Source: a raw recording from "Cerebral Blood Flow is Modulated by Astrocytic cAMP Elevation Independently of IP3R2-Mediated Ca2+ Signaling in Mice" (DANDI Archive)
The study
Astrocytes wrap the brain's blood vessels. The authors ask whether raising astrocyte cAMP changes vessel diameter, and whether this needs calcium release through the IP3 receptor type 2. A bacterial enzyme that makes cAMP under blue light (bPAC) is expressed in mouse cortical astrocytes by AAV.

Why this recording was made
It is one of many one-photon recordings of bPAC and control mice given blue pulses of different lengths. This is a control (C57BL/6J female, 10 weeks, ketamine-xylazine anaesthesia); what the controls express in place of bPAC is not stated. Somatosensory cortex is seen from above. Left: fluorescence of a red astrocyte calcium indicator, brighter when calcium rises; vessels are dark and single cells are not resolved. Right: smoothed change from the first 14 s (mid-grey none, white brighter, black dimmer; -20% to +20%). Blue light is on from 14.2 to 17.2 s; an even flash then is light leaking into the camera. The clip covers 0 to 89.4 s, 0.6 s per frame (3 raw frames averaged), and is an excerpt of a longer recording. Blood volume, movement and bleaching also alter brightness; motion and bleaching are uncorrected. Scale not recorded.

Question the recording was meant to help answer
Does blue light alone, without bPAC, change the astrocyte calcium signal or the vessels, and if so when and where?

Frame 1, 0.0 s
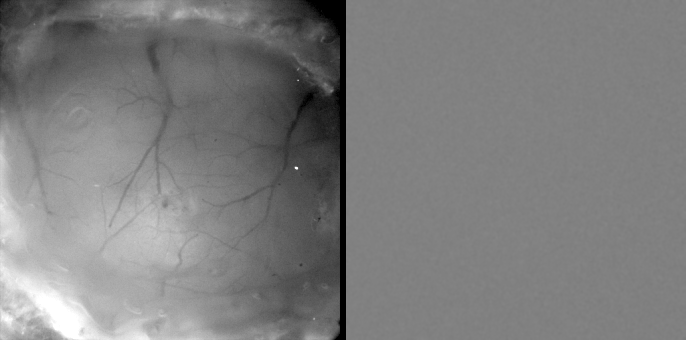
The astrocytes of this anaesthetised somatosensory cortex are at rest, with no light yet delivered: calcium indicator fluorescence sits close to its 14 s average everywhere, and the change map is almost uniform. Because this frame belongs to that average, the map shows only that no region departs strongly from baseline, not that calcium is low.

The indicator glow pools light from many astrocytes and their fine processes. Pial vessels cross it as dark, branching trees because blood carries no indicator and haemoglobin absorbs light; arteries and veins cannot be told apart with confidence here. Below the surface, astrocyte endfeet are known to sheathe penetrating vessels and capillaries, while smooth muscle and pericytes set vessel diameter. In other work, astrocyte calcium rises through IP3 receptor type 2 release from the endoplasmic reticulum, often driven by noradrenaline, and ketamine-xylazine dampens such activity.

In bPAC mice, blue light would make cAMP inside astrocytes. This control lacks the enzyme, so the coming 3 s pulse tests whether light itself, through heating, opsins or visual arousal, for instance, alters calcium or vessel calibre. A vessel response could also change brightness through blood volume, so dimming or brightening alone will not identify calcium.

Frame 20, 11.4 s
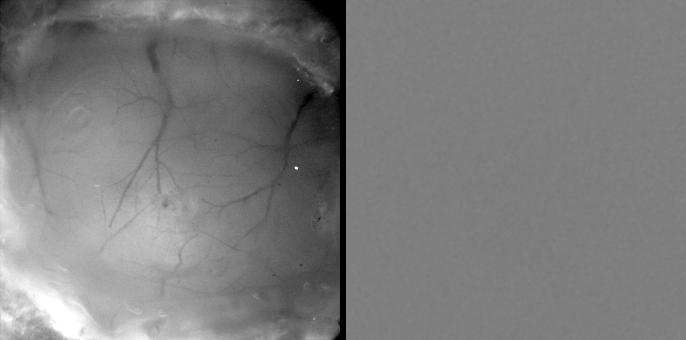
The astrocytes stay at rest through the first 11 s, with no wave or regional calcium rise. The change map remains near zero across the cortex, and its faint, field-wide shifts of about half a per cent up and down are no larger than the flicker between neighbouring frames. They could come from the lamp, or from blood volume changing slightly with breathing.

The pial vessels keep the same course and apparent width, so no large dilation or constriction is under way, though changes of a few per cent in diameter would be hard to see by eye at this magnification. Brief calcium events in scattered single astrocytes or endfeet could also be averaged away in this pooled signal. The quiet fits the damping of noradrenaline-driven astrocyte activity known under ketamine-xylazine, but one short baseline cannot show that anaesthesia is the cause.

This steadiness makes a sizeable regional change after the pulse easier to detect. It does not rule out slow bleaching: beneath the flicker, central cortex has slipped about 0.3% below baseline by 11.4 s while the border has barely moved.

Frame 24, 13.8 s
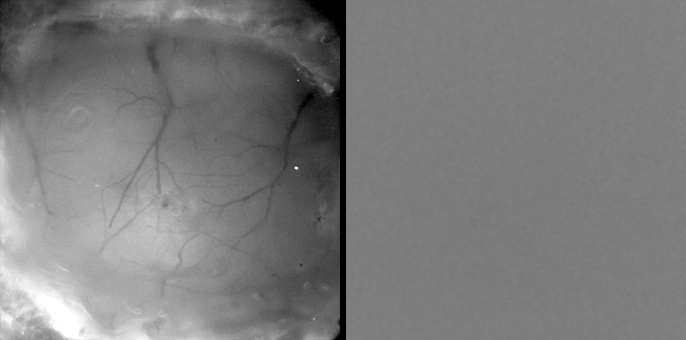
The astrocytes and pial vessels enter the light pulse without an event: from 11.4 to 13.8 s no patch of cortex brightens, no wave crosses it, and the vessel trees keep their course and apparent width. This is the last frame before blue light is due, and it shows no flash.

Probably, astrocyte calcium stores are releasing little in synchrony, and arterial muscle tone is holding steady or changing too little to see. Opposing changes in calcium and blood volume could in principle cancel, but matching them across the whole field would be unlikely.

One slow trend is already present before any blue light. Central cortex sits about 0.5-0.7% below baseline while the border has lost only 0.1-0.2%, as gradual bleaching of the indicator would produce, although a slight fall in resting calcium would look alike. Any later central dimming therefore has to be judged against this drift. No calcium wave or large vessel response is in progress, so one that begins after the pulse would not simply be the tail of an earlier event, though a single trial cannot exclude a spontaneous one.

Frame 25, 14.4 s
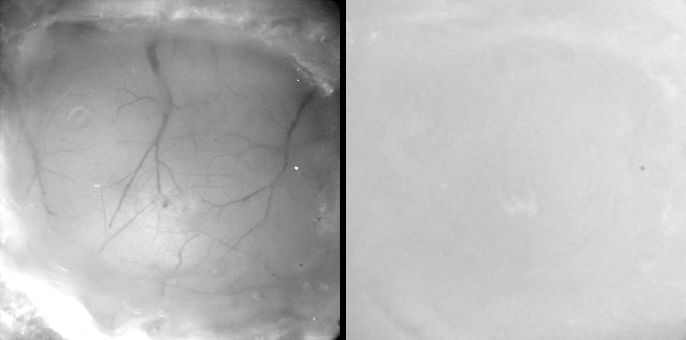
The blue pulse has now reached the cortex, but the astrocytes show no calcium response that can be separated from it. Brightness jumps by roughly 10-15% within one 0.6 s step, over parenchyma, vessels and the tissue bordering the exposed cortex. A calcium rise would be expected to follow the living astrocyte network, and in other work IP3-driven release usually takes longer to build and often begins in patches. This abrupt, field-wide step instead fits blue light leaking into the camera. Its size grades from about 10% at one side of the window to 15% at the other, so the blue light or its leak is probably uneven. A small central patch, near where several vessels meet, brightens about 1% more than its surroundings, probably from local scatter or autofluorescence.

The pial vessels keep their course and apparent width, as expected so early: arterial smooth muscle generally needs about a second or more to change calibre visibly. A small calcium or blood-volume change could be hidden under the leak, so the astrocytes' response can be judged properly only once the light goes off.

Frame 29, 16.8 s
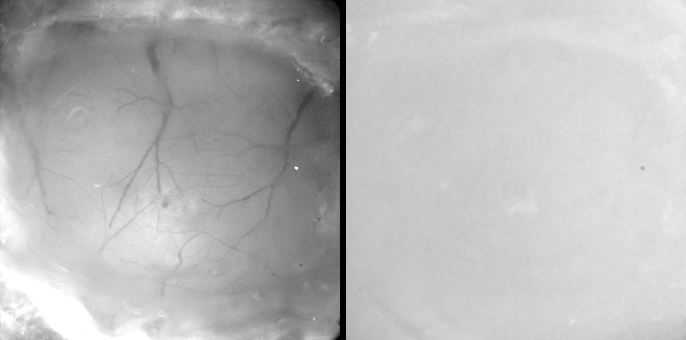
The astrocytes show no spreading or patchy calcium event during the 2.6 s of blue light delivered so far, but the indicator-rich cortex does something the border does not. Between 14.4 and 15.0 s central cortex brightens by a further 0.8% or so, while the bordering tissue gains only about 0.1-0.2%; both then hold a plateau. Leak alone should not build this way. Reversible brightening of the indicator by blue light is the likeliest reason: some red indicators are known to do this, for example R-GECO1 (PMC3586699) and jRGECO1a (PMC13167472), although which one is used here is not stated. A small, fast calcium rise cannot be excluded, but its quick saturation and smooth spread fit it less well.

The small central patch stays in place without growing, which supports scatter or autofluorescence.

The pial vessels hold their course and width. Their faint outlines in the change map are steady through the pulse, because vessels brighten about 0.3% less than the parenchyma beside them, so they indicate neither movement nor dilation. In other work, neuronal activity can begin dilating arterioles within about a second, so a large, fast dilation is becoming less likely here. A delayed response remains possible.

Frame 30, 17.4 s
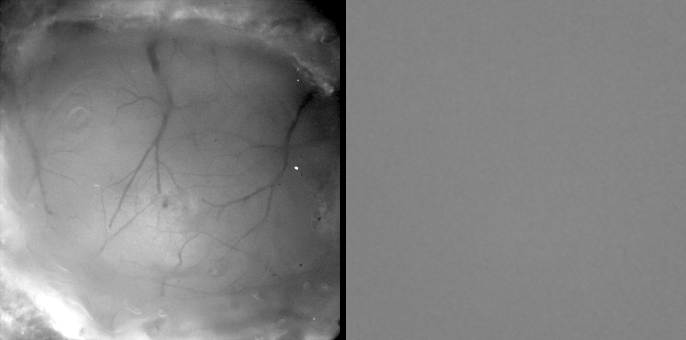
The astrocytes emerge from the 3 s pulse without a substantial calcium rise: once the blue light stops, the cortex returns within one 0.6 s step to about 1% above baseline or less. Astrocyte calcium must be pumped back into the endoplasmic reticulum or out of the cell, which in other work usually takes seconds, so a large rise hidden under the flash should have left a bigger, lingering residue.

A small excess does remain, and it is not uniform. Central cortex sits about 1.5% above its last pre-pulse level, the border only about 0.65%. The leak was no stronger in the centre, so this is not leftover leak. It has the same central weighting as the extra brightening that built up early in the pulse, which fits an indicator briefly photoactivated by blue light; a small true calcium rise is not excluded. Other controls given 3 s of blue light show a similar central excess at the same moment. The small central patch no longer stands out, supporting scatter or autofluorescence.

The pial vessels keep their course and apparent width and leave no outline in the map, so a large dilation or blood-volume change has not developed by now. Slower responses, which can peak seconds after a stimulus, remain untested.

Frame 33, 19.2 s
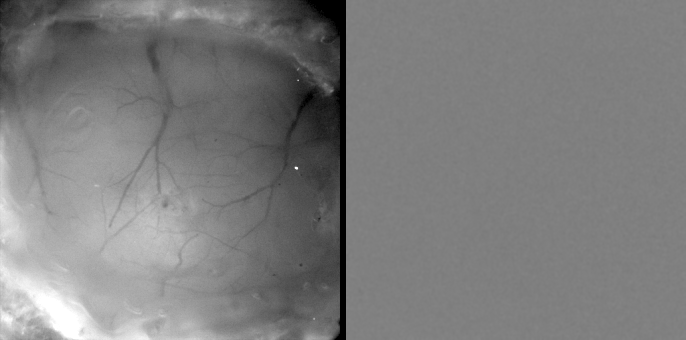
The astrocytes show no wave, patch or lasting calcium rise in the first 2 s after the light. What changes is the small central excess: measured against the border, it falls to about a third by 18.6 s, and central cortex is back at baseline by 19.2 s. That speed fits thermal recovery of a photoactivated red indicator; for purified R-GECO1 the half-life is about 0.6-0.9 s (PMC3586699). Pumping a true astrocyte calcium rise back into stores usually takes longer, though a very small, brief one cannot be excluded without a calcium-insensitive control. Part of the fade is shared with the border and may be lamp flicker.

The pial vessels keep their course, the larger ones hold their width to within about 1%, and no vessel-shaped dimming or brightening emerges in the map. In other work, blue light alone dilated surface arterioles by direct relaxation of smooth muscle, without raising astrocyte calcium and without changing veins (PMC5290324). Five seconds after light onset, no such dilation is seen in the larger vessels here, but arteries and veins are not distinguished and fine or penetrating arterioles are too small to judge. Slower responses remain possible.

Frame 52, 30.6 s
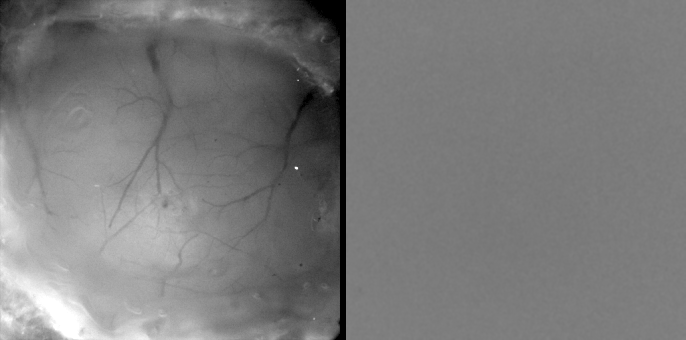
The astrocytes still show no calcium rise 13 s after the blue light ended: no wave, patch or regional brightening appears in the cortex up to 30.6 s. Astrocyte calcium responses in other work often appear within seconds to about ten seconds of a stimulus, so a large delayed response is now less likely.

The cortex instead settles below baseline from about 22.8 s onward, reaching about 0.9% in central cortex and 0.4% at the border by 30.6 s. The dip follows no vessel. It has the same central weighting as the slight drift seen before the pulse, so it looks like that drift continuing once the brief excess left by the light has faded. Slow bleaching of the indicator fits; an even lamp drift would not dim the centre more. A small rise in capillary blood volume, with more haemoglobin absorbing light, or a slight fall in astrocyte calcium remains possible.

The pial vessels keep their course, and the larger ones stay within about 1% of their resting width, so neither sustained dilation nor constriction has developed in them; fine and deeper vessels would escape detection.

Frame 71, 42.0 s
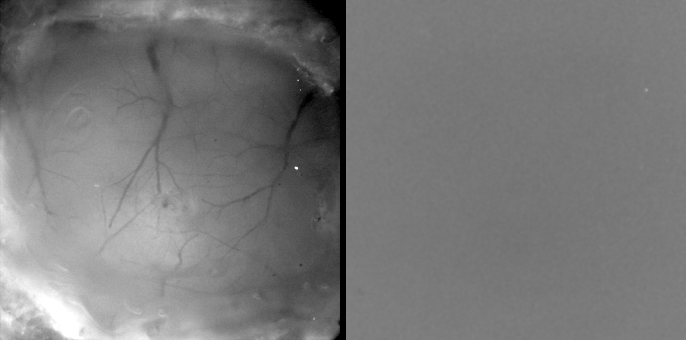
The astrocytes remain without a calcium rise 25 s after the light ended, and no wave or patch of brightening crosses the cortex between 30.6 and 42.0 s. The slight dip noted earlier instead deepens slowly, to about 1.5% below baseline in central cortex and about half that toward the border.

That broad, gradual profile has no front and follows no vessel. A simple lamp drift should dim everything by about the same fraction, so it explains the weaker border dimming less well. Bleaching where indicator is abundant and strongly lit fits better. More haemoglobin in the capillary bed or slightly falling resting astrocyte calcium could look similar, and nothing ties the dip to the blue pulse.

The pial vessels keep their course and apparent width, giving no sign of delayed dilation or constriction. A pinpoint brightening near the bony edge at 42.0 s was absent one step earlier; an isolated point outside the cortex is probably a camera artefact, not astrocyte activity.

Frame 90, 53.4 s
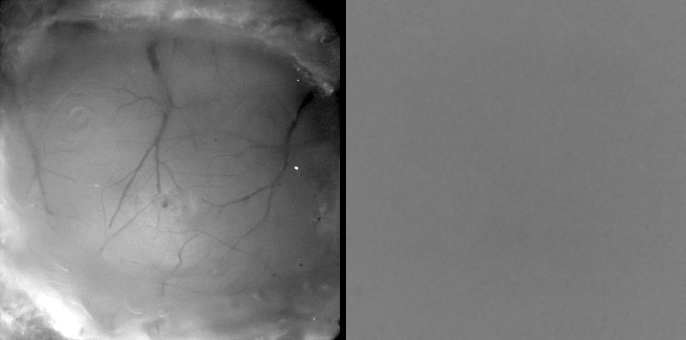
The astrocytes remain quiet 36 s after the light ended: between 42.0 and 53.4 s no wave, patch or regional calcium rise appears in the cortex. The dip persists, at about 1.5-2.5% below baseline in central cortex and roughly half that toward the border. It is deepest around 48-50 s and shallower by 53.4 s, but the border moves in step with the centre, so the swing is shared flicker and not evidence of a calcium fall and recovery.

Over so short a stretch, slow bleaching is neither confirmed nor excluded. A small change in capillary blood volume or resting astrocyte calcium also remains possible.

The pial vessels keep their course and apparent width, and no vessel outline emerges in the map, so a large, slow change in arterial muscle tone is also unlikely. The pinpoint seen at 42.0 s is gone one 0.6 s step later, as expected of a camera artefact.

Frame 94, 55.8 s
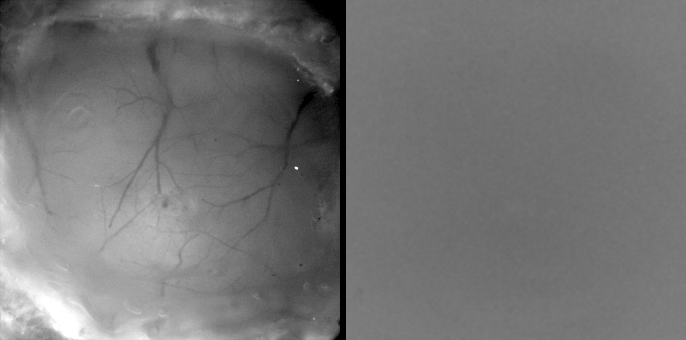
The astrocytes again produce no calcium rise: no wave, patch or regional brightening appears from 53.4 to 55.8 s, nearly 39 s after the light ended. The broad dip instead deepens abruptly, from about 1.5% to 2.7% below baseline in central cortex. The border dims at the same time, from about 0.7% to 1.4%, and so does the bright bony edge.

Because tissue outside the cortical window moves in step, this swing is unlikely to be a change in astrocyte calcium. Bleaching does not act this fast either. Lamp variation, or a whole-field effect such as breathing sampled at intervals, is likelier. A local change in capillary blood volume should have stayed within the cortex, although scattered light can carry part of it to the border. The slower central dimming beneath it is a separate matter.

The pial vessels keep their course and apparent width, and no vessel outline appears in the map, so nothing here indicates large dilation or constriction. The long delay also gives little reason to attribute the dimming to the blue pulse.

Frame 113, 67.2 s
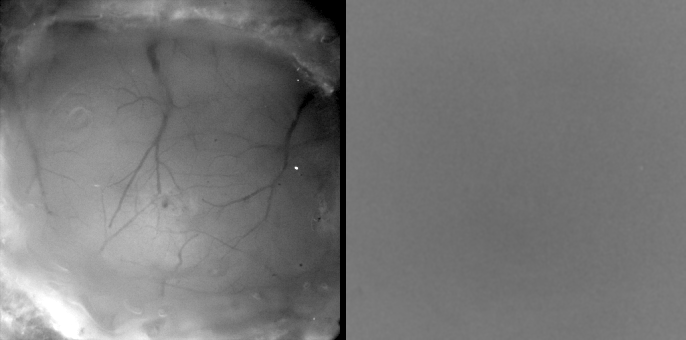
The astrocytes stay quiet to 67.2 s, 50 s after the light ended, with no wave, patch or regional calcium rise. The extra dimming at 55.8 s has largely reversed by 57.6 s, and smaller swings follow, so it was flicker.

Swings of about 1% or less within two seconds or so, shared by the cortex and the tissue around it, are too widespread and synchronous to suggest separate astrocyte events. Lamp variation or breathing sampled at intervals is likelier. Beneath them, the dip continues to deepen slowly, reaching about 2.6% in central cortex and 1.3% toward the border. This steady, centre-weighted loss fits slow bleaching, though a small change in capillary blood volume or resting calcium remains possible.

The pial vessels keep their course and apparent width, and no vessel outline emerges in the map, giving no sign of a late change in arterial tone.

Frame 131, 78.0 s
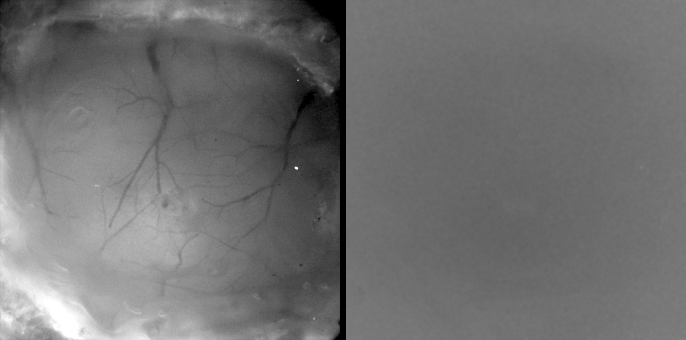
The astrocytes still show no calcium rise 61 s after the light ended, and no wave or patch of brightening crosses the cortex. The broad dip fluctuates until about 72.6 s, then looks deeper from 74.4 to 78.0 s, reaching roughly 3.7% below baseline in central cortex and 2% toward the border. The added loss is only about 1%, and the border shares in it, so it may be slow drift with flicker on top rather than an event.

A small central spot, where the flash was also slightly stronger, now dims about 0.3% less than its surroundings. If its glow is partly scatter or autofluorescence, as suggested earlier, it would carry less of a change in the indicator, which fits bleaching or a slight fall in resting astrocyte calcium. More haemoglobin in the surrounding capillary bed could look similar; the tissue has not moved enough to explain it.

The pial vessels keep their course and apparent width, with no vessel-shaped change, so large dilation or constriction remains unlikely. The delay gives little reason to blame the blue pulse.

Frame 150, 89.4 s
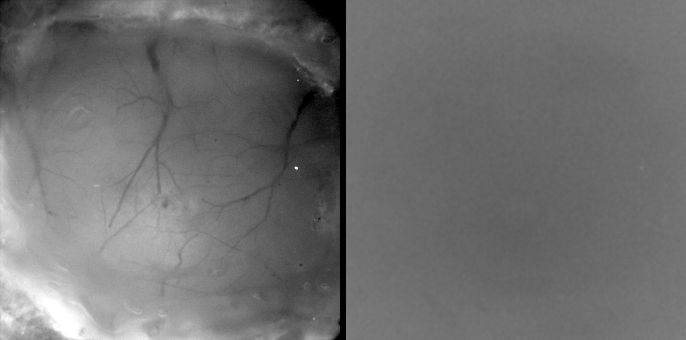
The astrocytes end the clip without a calcium rise: no wave, patch or regional brightening crosses the cortex up to 89.4 s, 72 s after the light ended. Two brief recoveries of about 1%, near 82 and 87 s, are shared by the border and reverse within a few seconds, so they are flicker. The broad dip reaches about 4.3% below baseline in central cortex and 2.4% toward the border. Its centre-weighted decline was already under way before the pulse, and other controls lose about 3-5% over the same period whether lit for 0.2, 1 or 3 s. Gradual bleaching therefore fits best, though a slow fall in resting calcium or more haemoglobin is not excluded. The small central spot still dims less than its surroundings, as expected if little of its glow comes from indicator.

The larger pial vessels end within about 1% of their starting width, so the muscle of any arteries among them shows no clear change in tone.

In this one anaesthetised control trial, then, blue light without bPAC evoked no sustained astrocyte calcium rise and no response in the larger pial vessels. A central excess of about 1% at light-off, gone within about 2 s, is probably indicator photoactivation. By contrast, one bPAC mouse given only 0.2 s of light brightened by about 40% in central cortex within 5 s, so a response of that kind would have been obvious. Single-cell or endfoot events and changes in fine or penetrating arterioles would be missed.

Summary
Astrocytes sheathe cortical vessels with endfeet, while smooth muscle and pericytes set vessel diameter. In bPAC mice, blue light would make cAMP inside astrocytes; this control lacks the enzyme. From 0 to 13.8 s the astrocytes show no wave or regional calcium rise, the pial vessels hold their course and width, and central cortex already dims slightly more than the border. During the pulse (14.4 to 16.8 s), brightness steps up by roughly 10-15% over parenchyma, vessels and border. Nearly all of this vanishes by 17.4 s, so it is light leak. On top of it, central cortex gains a further 0.8% or so early in the pulse, and an excess of about 1% is left at light-off, back to baseline by 19.2 s. That fits a red indicator briefly photoactivated by blue light. No sustained calcium rise follows through 89.4 s, and the larger vessels stay within about 1% of their resting width. Central cortex dims slowly, by 0.9% at 30.6 s and 4.3% at 89.4 s, about twice as much as the border. Gradual bleaching is the likeliest cause, but more haemoglobin or a small fall in resting calcium is not excluded.

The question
The movie answers this partly. Blue light without bPAC evoked no sustained or regional astrocyte calcium rise and no calibre change in the larger pial vessels, either just after the pulse (17.4 and 19.2 s) or later (30.6 to 89.4 s). It did leave a small central excess that faded within about 2 s; indicator photoactivation is likelier than calcium, but a small calcium response is not excluded. The slow central dimming cannot be put down to the light: it was under way before the pulse, and other controls lose about 3-5% whatever the pulse length. For comparison, one bPAC mouse given 0.2 s of light brightened by about 40% within 5 s. Single-cell or endfoot events and changes in fine or penetrating arterioles would be missed, and this is one anaesthetised trial.

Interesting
First, the central excess during and just after the pulse appears in other controls given 3 s of blue light, and more weakly after 1 s in this mouse. R-GECO1 is photoactivated by blue light and recovers with a half-life of about 0.6-0.9 s (PMC3586699), and jRGECO1a also brightens falsely (PMC13167472). Confidence that the excess is real is high, in photoactivation moderate, since the indicator is not named. The same pulse on mice expressing a calcium-insensitive version of the indicator would test it.

Second, central cortex dims more than the border. Confidence in the dimming is high and in bleaching moderate; slowly rising capillary blood volume or falling resting calcium could contribute. Blue light alone can dilate surface arterioles by relaxing smooth muscle, without raising astrocyte calcium (PMC5290324), but no such dilation shows in the larger vessels here, and arteries were not told from veins. Trials without the pulse, plus haemoglobin reflectance imaging, would separate these.

Third, a small central patch brightens about 1% more during the flash and later dims less than its surroundings, while the tissue stays still. It may be autofluorescent or scattering tissue with little indicator, perhaps an injury or injection site. Confidence is low to moderate; spectral imaging and histology for reactive astrocytes and indicator expression would test it.

Fourth, no spontaneous astrocyte wave appears in 89 s. This fits noradrenergic damping by ketamine-xylazine. The large response of a bPAC mouse under the same anaesthesia shows that such imaging can report big signals, but expression in this mouse was not tested. Confidence in the cause is low; recording the same mouse awake, with a startle stimulus, would test it.

